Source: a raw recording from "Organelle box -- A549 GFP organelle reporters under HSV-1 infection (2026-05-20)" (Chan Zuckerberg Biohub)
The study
Live A549 human lung adenocarcinoma cells, each well carrying one of eight GFP-tagged organelle markers, are left uninfected or infected with mCherry-tagged herpes simplex virus 1 (HSV-1) at MOI 3 and imaged by spinning-disk confocal.

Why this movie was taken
It is one of 16 fields from infected well B5; uninfected well A5 (9 fields) is the control with the same marker. It was not selected for its content, and fields of one well may overlap. Four panels show one field: top left, GFP-RPL36 (ribosome marker), a maximum projection that may not span the cells' depth; top right, label-free phase reconstructed from brightfield, one plane; bottom left, viral mCherry, which fills infected cells, one plane; bottom right, Hoechst (DNA), one plane. There are 8 frames, at 0, 3, 6, 9, 12, 15, 18 and 21 h after virus was added; 0.349 µm per pixel. Cells can move, divide or detach unseen between frames. Fluorescence is reduced in size and shown at gamma 0.7 with fixed contrast; the brightest parts can saturate. Bleaching, drift and focus are not corrected.

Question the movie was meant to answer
What, if anything, happens to the ribosome marker, cell shape, nuclei and viral signal over 21 h after HSV-1 is added?

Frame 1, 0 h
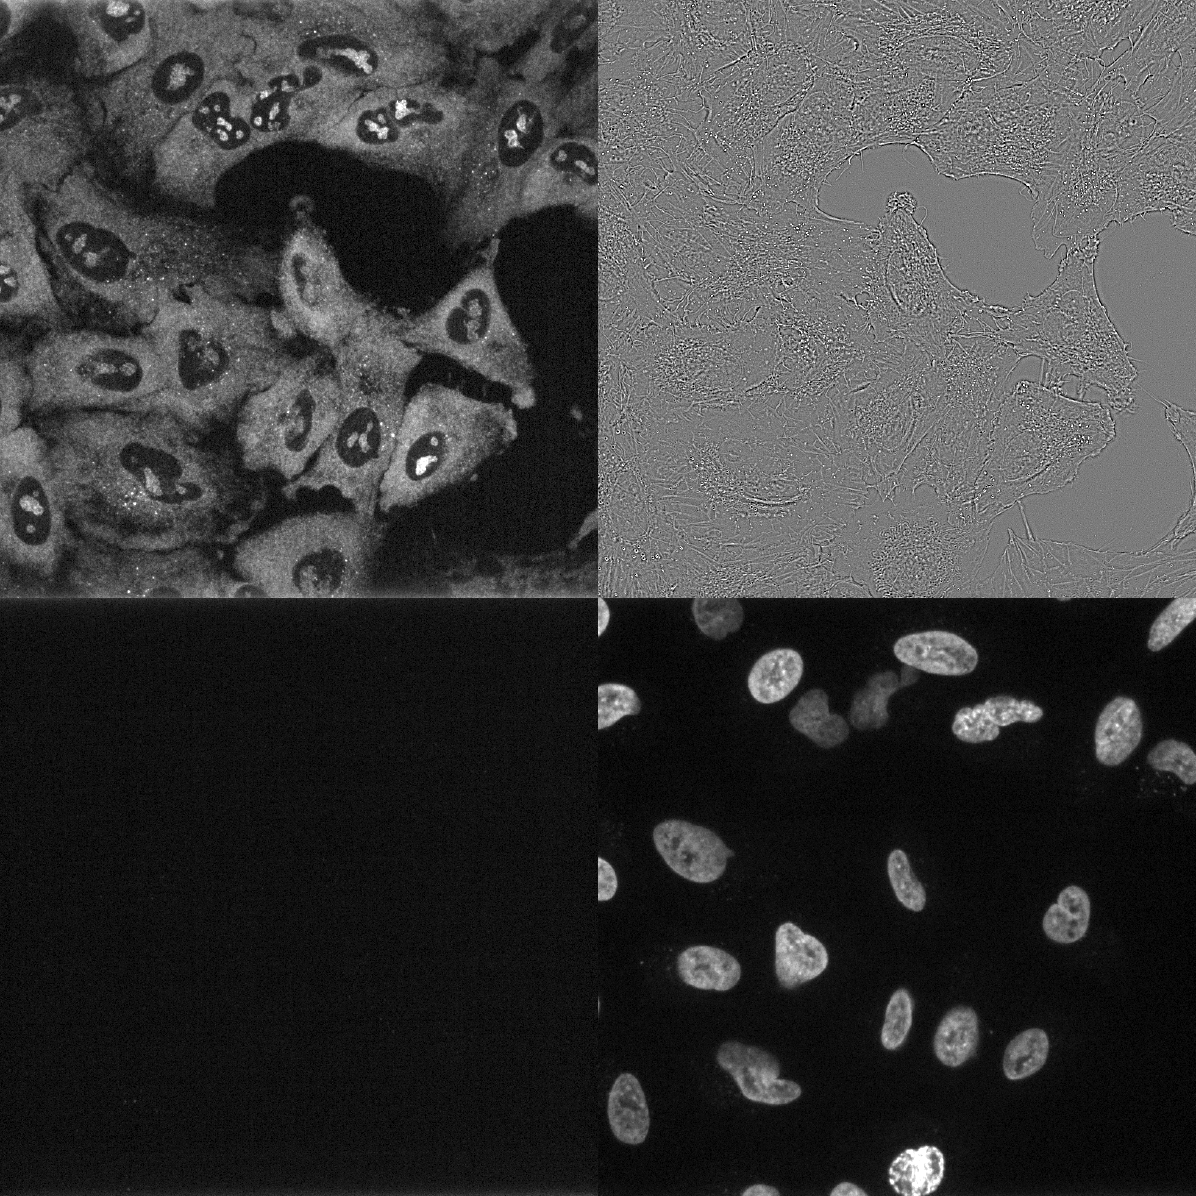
These A549 lung epithelial cells are running their ribosome production line, which RPL36-GFP lets us follow. RPL36 is a large-subunit protein, known to be made in the cytoplasm, imported into the nucleus and assembled onto rRNA in the nucleolus before new subunits are exported. The marker's pattern here fits that route: it fills the cytoplasm and concentrates in nucleoli, leaving the nucleoplasm dark, with nucleolar brightness varying between cells. Nucleoli also match Hoechst-poor holes in many nuclei.

HSV-1 will test this system. In other work, the virus delivers its DNA to the nucleus, builds replication compartments that displace chromatin and remodel nucleoli, and degrades host mRNA while still needing host ribosomes to translate its own proteins.

At 0 h, no cell shows mCherry above background, as expected before viral gene expression; this cannot tell us which cells virions have reached. Most cells are flat, spread and in contact, with thin edges and fibres bordering cell-free gaps. Most nuclei are smooth ovals, but several are lobed or folded, so irregular nuclei predate any viral effect. One nucleus near the lower edge has bright, clumped chromatin while still excluding cytoplasmic RPL36, so its envelope is probably intact; it may be entering prophase, though early death is possible.

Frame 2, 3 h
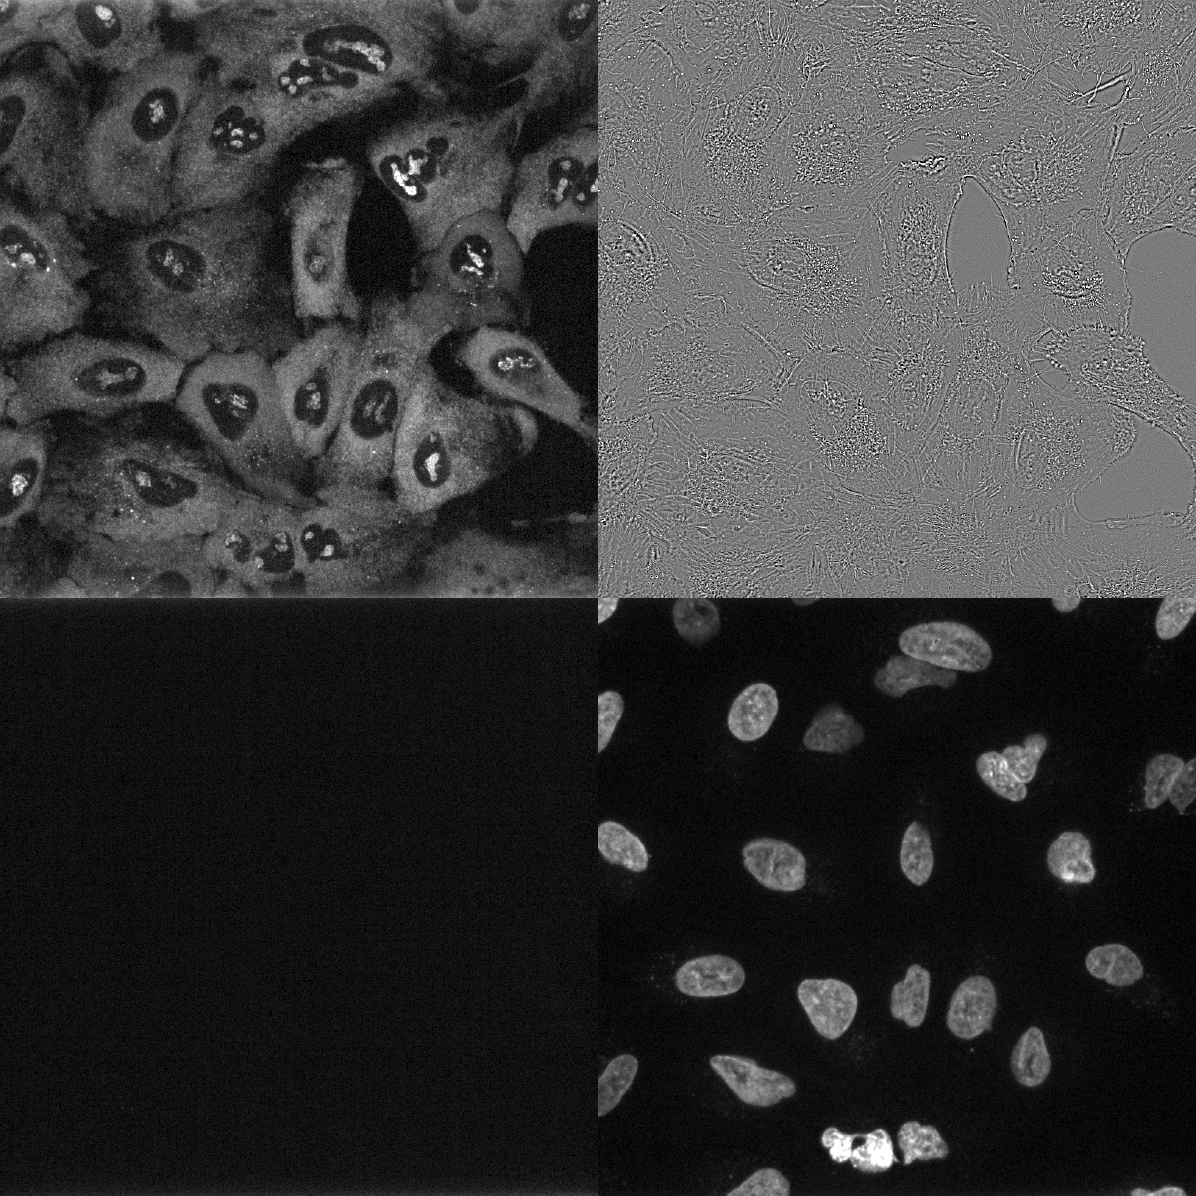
The cells are still running a recognisable ribosome production line and moving freely, with no detectable viral output yet. RPL36 remains concentrated in nucleoli against a dark nucleoplasm and fills the cytoplasm, so its overall distribution has not changed. mCherry is still at background. Virions may have entered and early viral genes may be active, since the reporter must first be expressed, mature and accumulate.

Cells around the upper gap have spread and migrated into it, leaving a small oval opening. This needs working actin and adhesions, and resembles ordinary migration of A549 cells.

The cell with clumped chromatin has probably divided unseen: in its place sit two bright, neighbouring nuclear groups, both with RPL36-rich nucleoli. This favours the prophase reading over early death. One group is strongly lobed, perhaps from imperfect segregation. Some other nuclei look smoother in Hoechst, but a slight focus change could explain that, so it is not yet evidence of viral chromatin remodelling.

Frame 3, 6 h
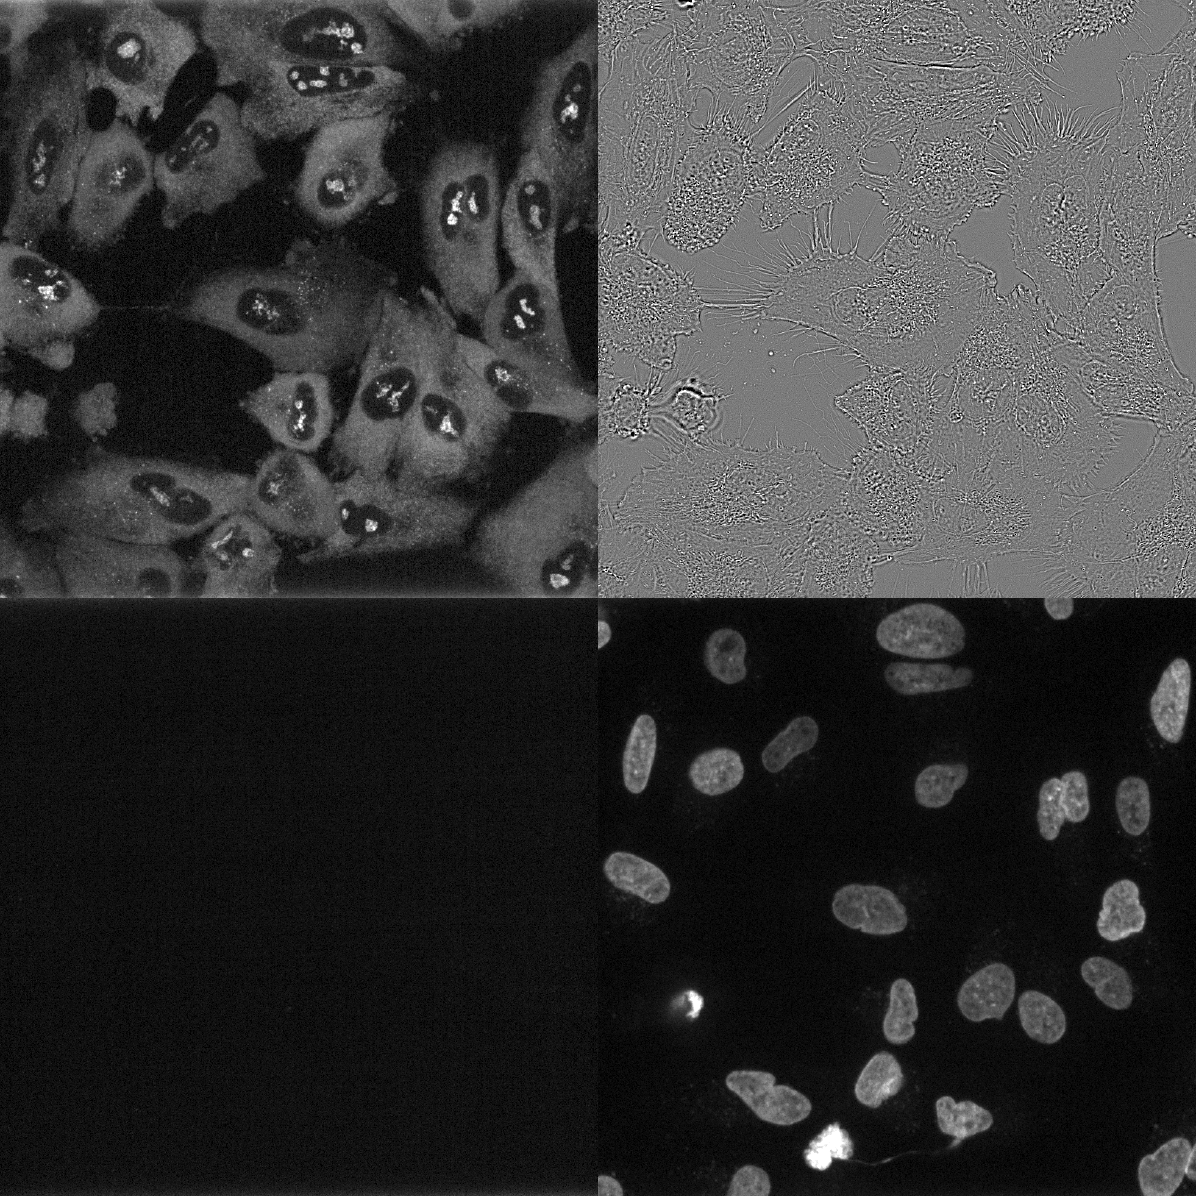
The cells have reversed their spreading: the nearly continuous sheet has loosened into strips, clusters and some single cells, and cell cover has dropped from about 85% to 72% of the field. Spiky retraction fibres at many edges show that these cells drew back while still anchored at points, probably because contractility rose or adhesion weakened. Uninfected fields with the same marker go the other way over these hours, spreading to close their gaps. Infection is therefore the likely cause even though mCherry is still at background, although a difference between the two wells cannot be excluded.

Ribosome production looks largely preserved: most nuclei keep RPL36-rich nucleoli in a dark nucleoplasm, and no clear viral remodelling of chromatin is visible. In the left gap, one cell is probably dying, with a small, intensely condensed nucleus in a rounded, blebbing body and little RPL36 structure.

The presumed daughter nuclei have moved apart but seem joined by a thin Hoechst-positive thread, probably a chromatin bridge. The brighter one is still densely clumped and holds at least about twice the Hoechst signal of its sister in this plane, which also supports faulty segregation.

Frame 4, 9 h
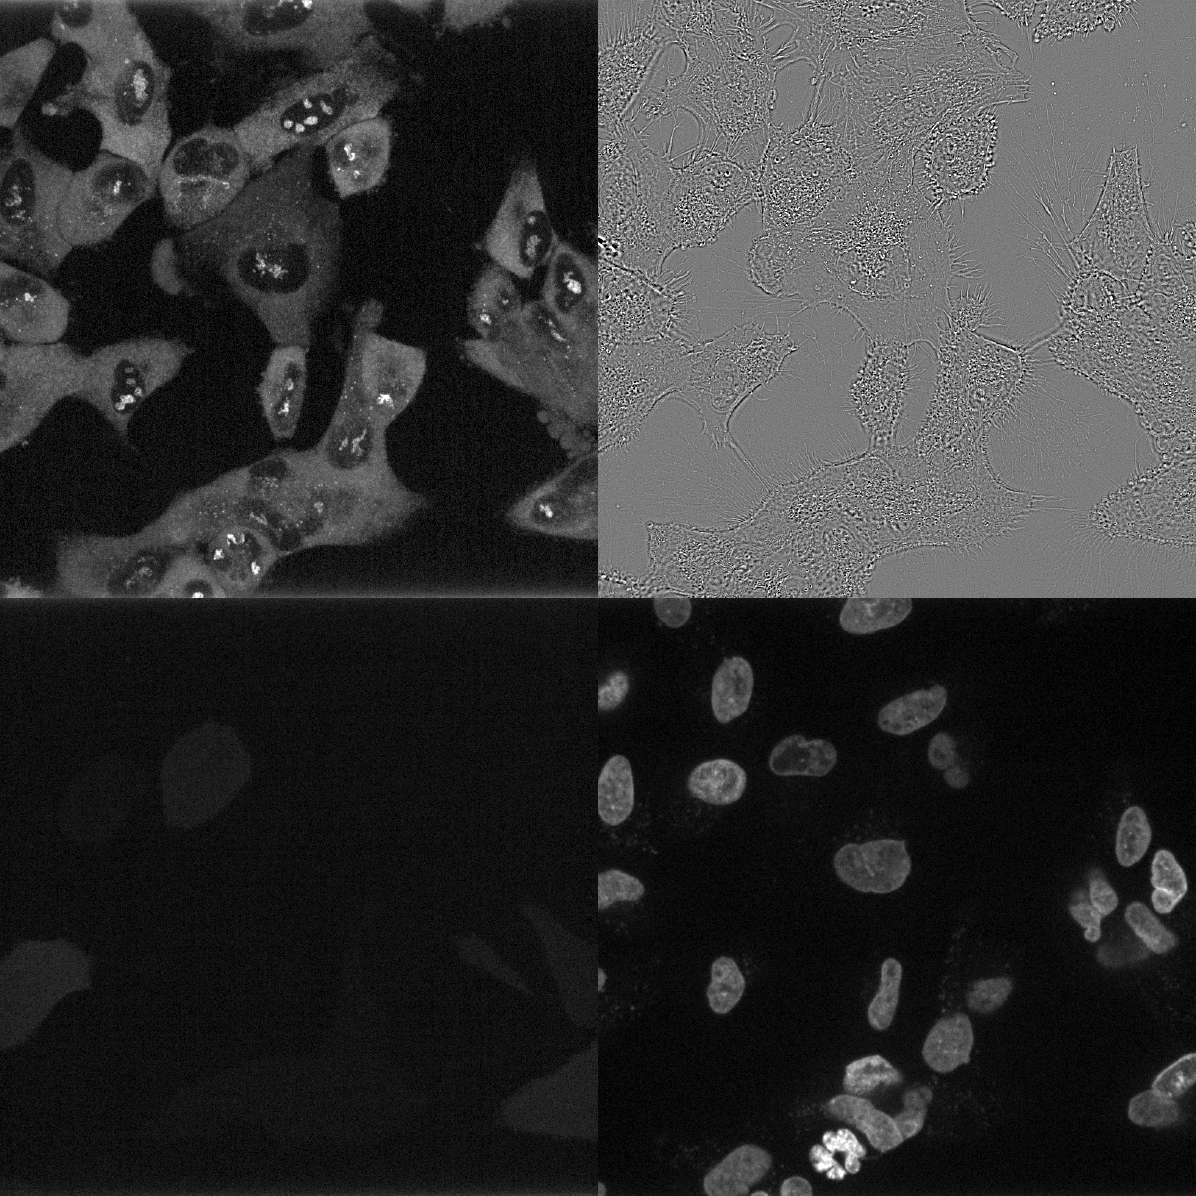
Viral gene expression has become detectable: several cells now carry faint mCherry, at different levels, so infection is progressing unevenly. One of the brightest, in the upper left cluster, also has the clearest nuclear change. Its Hoechst signal is pushed toward the rim around dark areas, and compact RPL36-rich nucleoli are missing from its nucleus. This fits viral replication compartments displacing chromatin and disrupting nucleoli, though neither label shows viral DNA. A bright RPL36 line beside this nucleus is unexplained. Other cells, including the mCherry-positive one at lower right, keep bright nucleoli, so ribosome assembly sites are not uniformly lost.

Cells have regrouped into tighter clusters as gaps widened. In the lower cluster, several nuclei with dim nucleoli share RPL36-filled cytoplasm without obvious borders and with very faint mCherry. Fusion is possible, but so is overlap. The densely clumped nucleus has become a ring of lobes yet retains bright nucleoli, arguing against completed apoptosis. Its long Hoechst thread has shortened to a faint stub reaching toward the adjacent nucleus, so the bridge may persist as the presumed sisters come back together.

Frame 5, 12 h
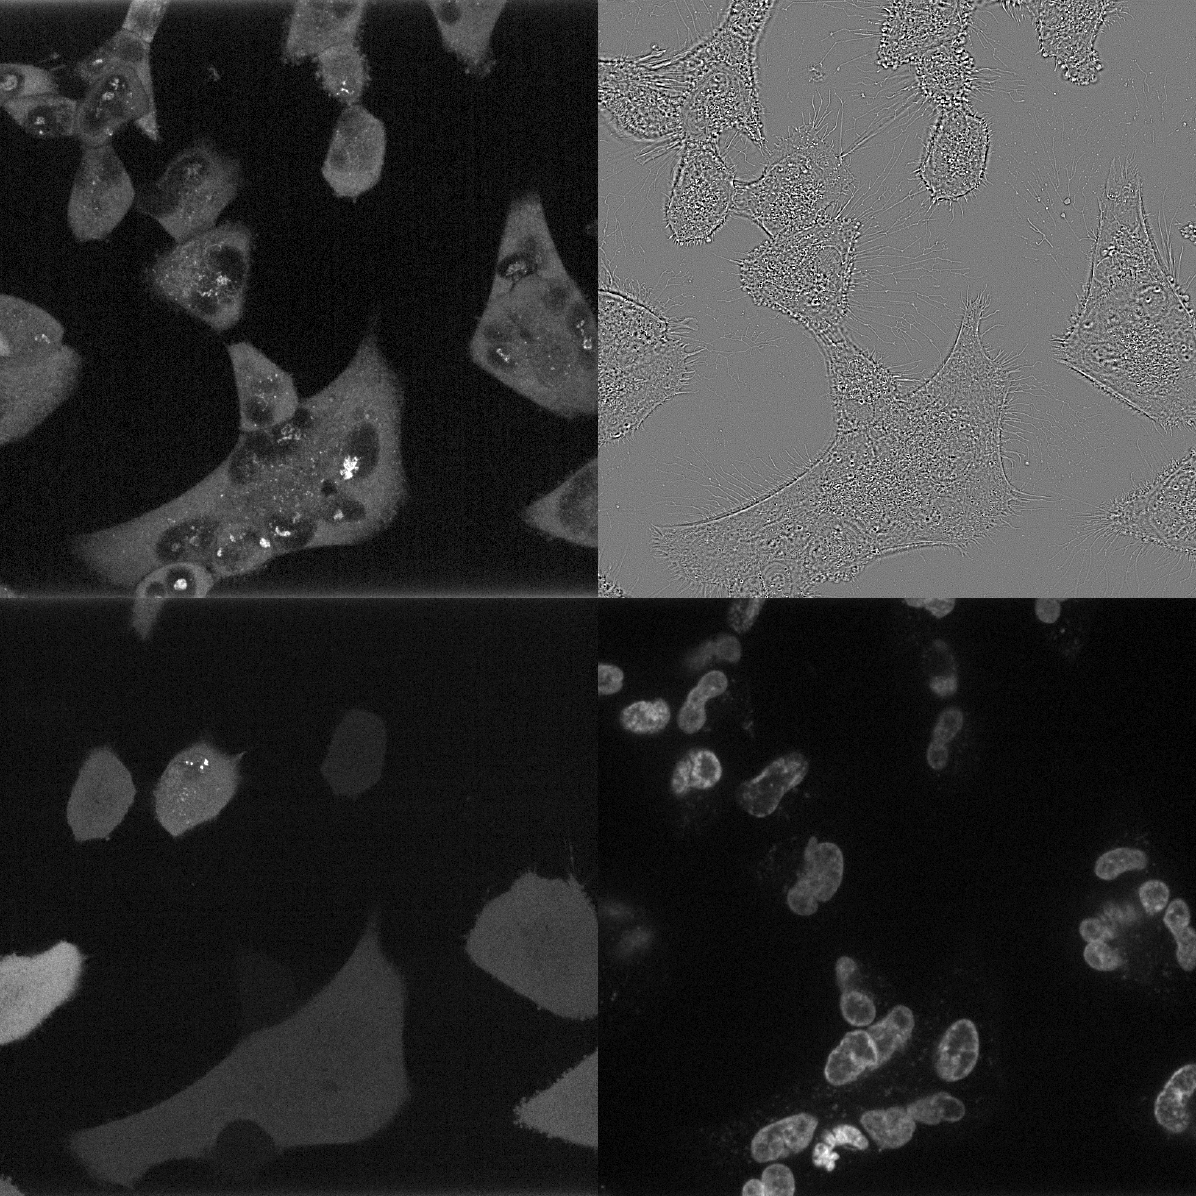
The lower cluster has probably fused into a syncytium: mCherry now fills one continuous body at nearly even intensity around about six nuclei, with no internal borders. At 9 h, overlap was still plausible; this shared signal makes it much less so. HSV-1 glycoproteins can drive such fusion in other systems. Adjoining cells remain separate, including the clumped-nucleus cell, which appears as a mCherry-poor hole, so its chromatin defect need not be viral. The infected group on the right may also be fused.

Viral expression has risen sharply but unevenly, and the sheet has contracted further into isolated bodies with retraction fibres. In two strongly mCherry-positive upper cells, chromatin lies toward the nuclear rim and nucleolar RPL36 is weak, fitting replication compartments displacing both. Yet the syncytium keeps one very bright nucleolus among dimmer ones, so even nuclei sharing cytoplasm differ. Cytoplasmic RPL36 persists, consistent with retained ribosomes, though it does not measure translation.

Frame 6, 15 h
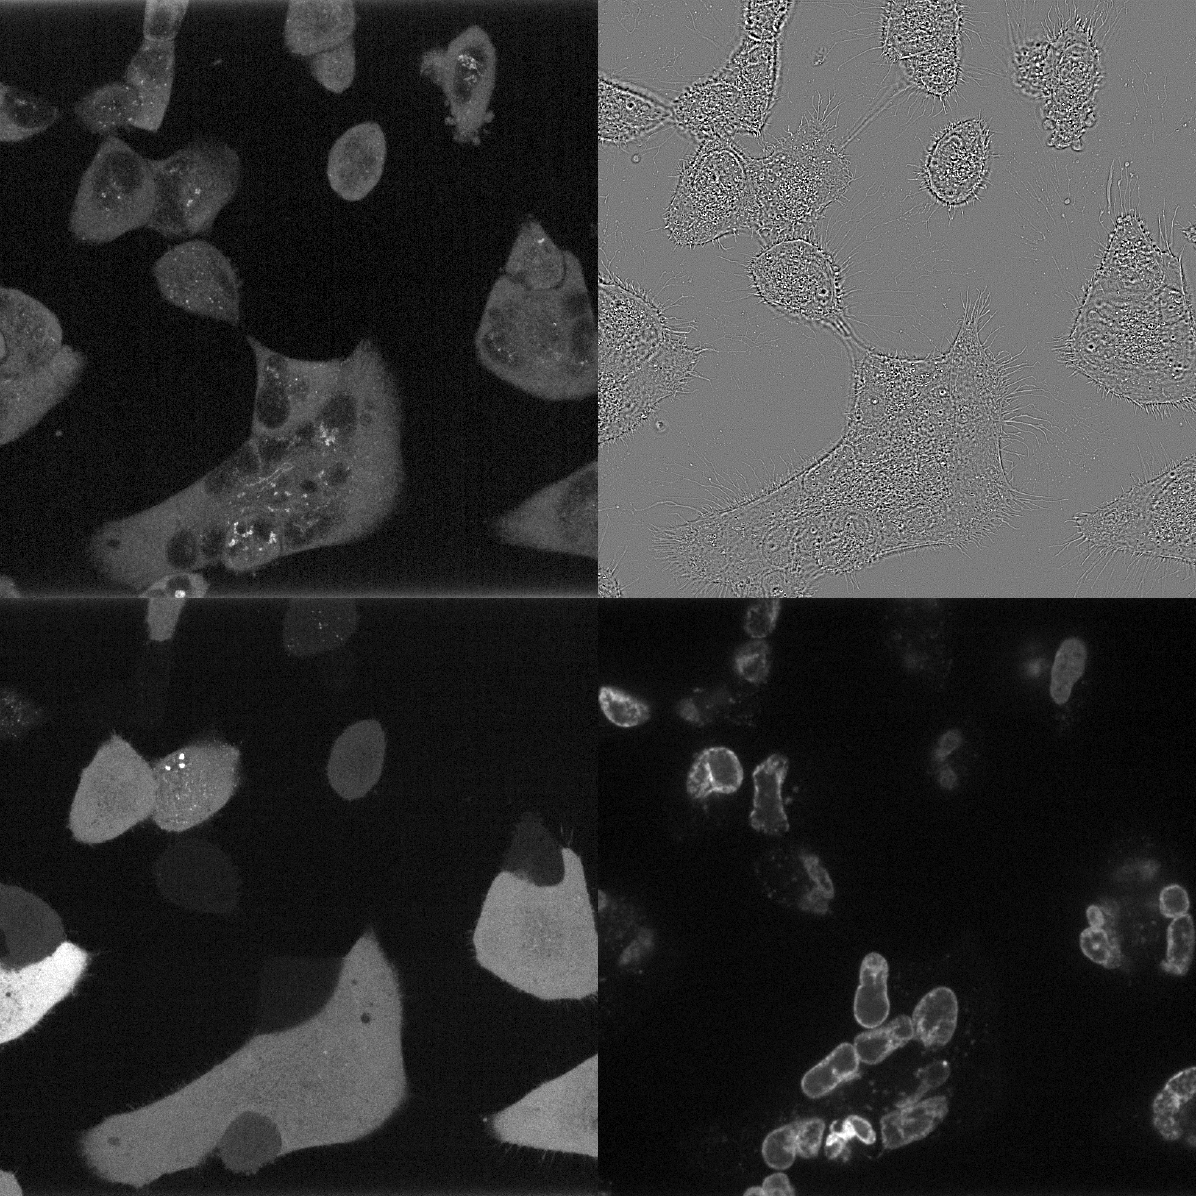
Infected nuclei are now being reorganised as viral expression climbs. In the syncytium, Hoechst has gone from mottled interiors to bright rims around dim centres, as expected if replication compartments push chromatin outward. Its compact RPL36-rich nucleoli have largely disappeared, while RPL36 forms bright threads between the nuclei. This suggests disrupted ribosome assembly sites and relocated marker, but released nucleolar protein, aggregates or association with membranes are all possible. Cytoplasmic RPL36 persists.

The small cell adjoining the syncytium has very little mCherry yet similar rimmed chromatin, so reporter level is a poor clock for nuclear change. Its sharp border, and those in the left and right groups, show that fusion is selective.

mCherry has appeared in additional upper cells, from delayed expression or secondary spread. Contraction has levelled off: cells still cover about 37% of the field, as at 12 h, and the syncytium has not shrunk, so its adhesions still hold. Some bodies stay linked by thin tethers. The lobed, blebbing cell at upper right lacks clear mCherry, so its stress cannot be assigned to viral expression.

